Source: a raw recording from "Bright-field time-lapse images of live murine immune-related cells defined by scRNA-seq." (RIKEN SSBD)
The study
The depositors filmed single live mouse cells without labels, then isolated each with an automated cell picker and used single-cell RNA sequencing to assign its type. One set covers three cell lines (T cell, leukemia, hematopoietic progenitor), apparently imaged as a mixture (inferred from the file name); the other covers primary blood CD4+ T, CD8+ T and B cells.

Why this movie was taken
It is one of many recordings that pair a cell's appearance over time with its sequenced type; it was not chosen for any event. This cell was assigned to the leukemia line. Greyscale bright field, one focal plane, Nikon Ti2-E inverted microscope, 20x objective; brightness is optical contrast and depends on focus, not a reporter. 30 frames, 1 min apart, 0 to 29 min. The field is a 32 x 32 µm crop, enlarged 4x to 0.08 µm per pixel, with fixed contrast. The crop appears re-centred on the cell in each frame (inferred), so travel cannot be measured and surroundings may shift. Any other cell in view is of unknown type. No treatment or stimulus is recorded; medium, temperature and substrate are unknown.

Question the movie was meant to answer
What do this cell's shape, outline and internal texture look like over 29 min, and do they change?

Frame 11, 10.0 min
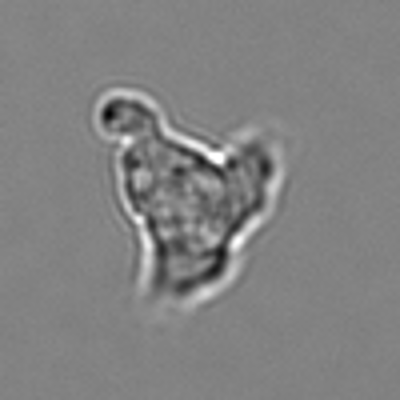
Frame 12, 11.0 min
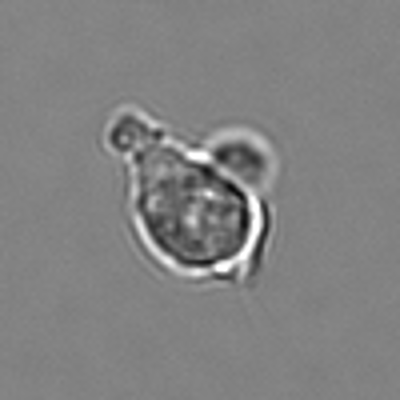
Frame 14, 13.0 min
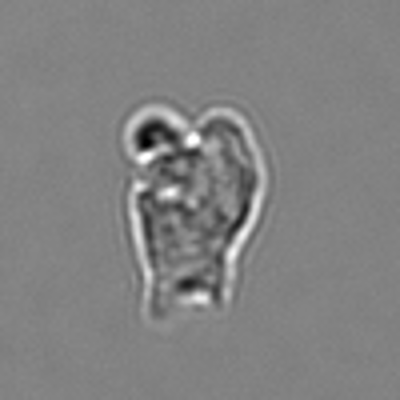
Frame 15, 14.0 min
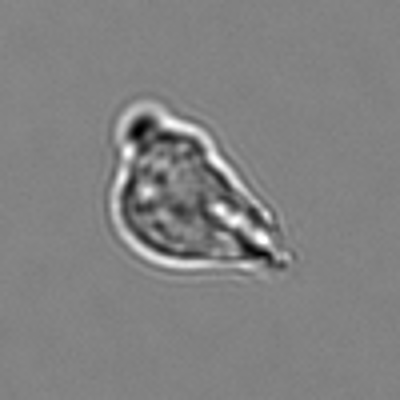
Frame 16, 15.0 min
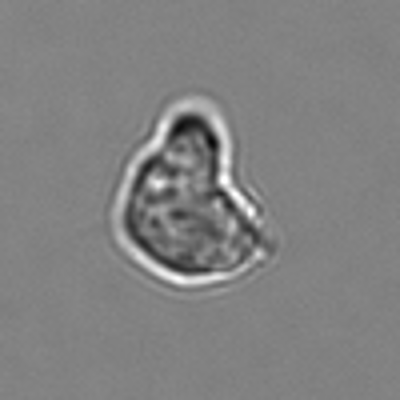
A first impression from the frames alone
The rear seems to store polarity, even through near-rounding and loss of the knob. Frames: the cell loses its broad front at 11, 15 and 25 min and is almost round at 25 min. The knob merges into the body at 15 and 26 min, yet the same end keeps trailing and each lasting new front forms away from it. Known: in leukocytes, myosin-rich rears can suppress nearby protrusion. Inference: the rear site, not the knob's shape or the front, may hold the direction memory. The near-round cell at 25 min is the strongest test here, because a symmetric reset could have let the front form anywhere.

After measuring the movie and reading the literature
One persistent tail stays at the cell's rear
One crawling mouse leukaemia cell kept the same end at its back while it turned, paused and nearly rounded up for half an hour, but its tail was still visible when it was roundest, so the movie does not show a stored memory of direction.

The test this claim needs, a round cell whose knob has really gone, is not in the movie: no frame shows both. Its cause (myosin, ERM proteins, ROCK) cannot be tested in an unlabelled, untreated cell. The test that could be run, whether the rear predicts the next move better than the previous move does, did not favour memory in this cell: mean cosine 0.68 against 0.68.

What is seen is one crawling cell with a compact dark knob at one end and a changeable front at the other. The crop follows the cell, so travel was recovered from the fixed background; two-minute checks agreed in 28 of 28 and added shifts were recovered in 58 of 58. Re-centring therefore did not create the pattern, though one focal plane may hide thin or raised fronts.

The cell travelled 87 µm net. In 28 of 29 minutes its next step lay in the half facing away from the knob, but in only 22 within 60 degrees of straight ahead. In all seven compact frames the step was in that half, yet three were almost sideways (76 to 85 degrees), including 11 min, one of the reader's own cases. New area was in the far half in six of seven. The knob end was nearer its old position than the opposite end in 27 of 29 steps, with two near ties. So the same end keeps trailing.

At 25 min, the proposed strongest case, the body is nearly round but the knob is obvious. At 26 min the knob has tapered, but the cell is already elongated. Lobes form beside the knob at 11-13 min, and one step at 17 min points rearward. The rear axis swings over 206 degrees, so no direction in the dish is held.

One result leans the other way: in a joint regression the rear axis keeps weight beside the previous step (0.38, interval 0.18 to 0.76). Because axis and step share the cell centre, a dragged tail would give this too.

One of five other movies has a comparable knob. It persists, but only 22 of 29 steps align and time-shifted pairings usually match them. The other four cannot test the idea.

The nearest paper opened already shows stable, myosin-dependent rears in neutrophil-like cells and cites directional memory; another shows round yet polarised leukaemia cells. What remains is an unlabelled example of a lasting uropod-like rear in one mouse leukaemia-line cell. That it is a uropod is inferred from shape; whether it steers is untested.

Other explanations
The first rival concerns who steers and can hold together with the best explanation, so probabilities need not sum to one.
1. Front-led steering with a passively dragged tail (about 40% as the underlying mechanism). For: the previous step predicts as well as the rear axis in this cell; sideways fronts occur. Against: the axis keeps an independent weight in both cells. The lagged rear-follows-front correlation is weak (0.18; 0.03 in plate14_86).
2. Rear memory independent of the visible knob (about 5%). For: the same end trails after the tapered frame 27. Against: that frame is elongated with a dark tip; the knob is present at 25 min.
3. Ends swapped unseen between frames (about 3%). Against: knob displacement and granule position; 27 of 29 steps keep the end.
4. External gradient or flow (about 10%): unrecorded, untested; the turn of roughly 90 degrees in the track argues only against a fixed one.
5. Re-centring, drift or display artefact making the trailing pattern (about 2%): closure 28 of 28 and injected shifts 58 of 58. One focal plane could hide thin or raised fronts, including at the compact frames.

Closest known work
Nearest: PMC8595366 (passages read): HL60 neutrophil-like cells keep stable front-rear polarity; myosin II makes the rear of strongly polarised cells refractory to receptor input. It describes an earlier study, Prentice-Mott 2016 (not opened; not found), where a subset of neutrophil-like cells kept directional memory through removal and return of chemoattractant, partly linked to moesin. Same: a lasting rear that biases new fronts. Differs: stimulus-driven, in channels, with perturbation.
PMC7010256 (passages read): some human CLL cells are round in shape yet have polarised CD50/CXCR4. Same: leukaemia cells round but polarised. Differs: marker images, not which end leads next.
PMC2808253 (passages read): microtubules needed for uropod stability and persistence in T cells.
PMC9763939 (passages read): leukaemic B-cell lines crawling with pronounced uropods; ROCK or CK1 inhibition disrupts polarity.
PMC10150694 (passages read): active fronts and rears in HL60 are both committed to their fate.
PMC2276041 (passages read): T-cell uropod as a trailing projection about 3-5 µm long.
PMC9395945 (passages read): dendritic-cell directional persistence; memory discussed for Dictyostelium.
PMC4982870 (uropod review): could not be opened.
Left as new: only an unlabelled example in one mouse leukaemia-line cell; no new mechanism.

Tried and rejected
Went against memory: rear axis no better than previous step in this cell; three sideways starts among seven compact frames, and weaker alignment when compact (0.53) than elongated (0.71); one rearward step (frame 18). In plate14_86: 22 of 29 steps, 22 of 28 time shifts at or above the true alignment; the one frame there with whole-outline aspect ratio <1.35 (frame 13) steps at 128 degrees, though that outline is T-shaped, not round.
Went for a rear bias: the main cell's time-shift null (true 0.67, shifted mean 0.38, maximum 0.70, 1 of 28 at or above) and the regression weights.
Limits: the axis and the step share the centroid, so agreement is partly built in. Knobs were marked by hand and not blind; with 0.8 µm jitter the main count stays 27-28, and plate14_86's 20-22. The '24 of 24 steps >2 µm' count depends on the cutoff: 27 of 28 above 1 µm. Registration was weaker in plate14_86 (closure 23 of 24; some peaks as low as 0.25 at first pass). Automatic granule tracking jumped between objects before frame 24 and was not used there. The segmentation includes the halo, clips a thin front at frame 20 and the crop edge at frame 29.

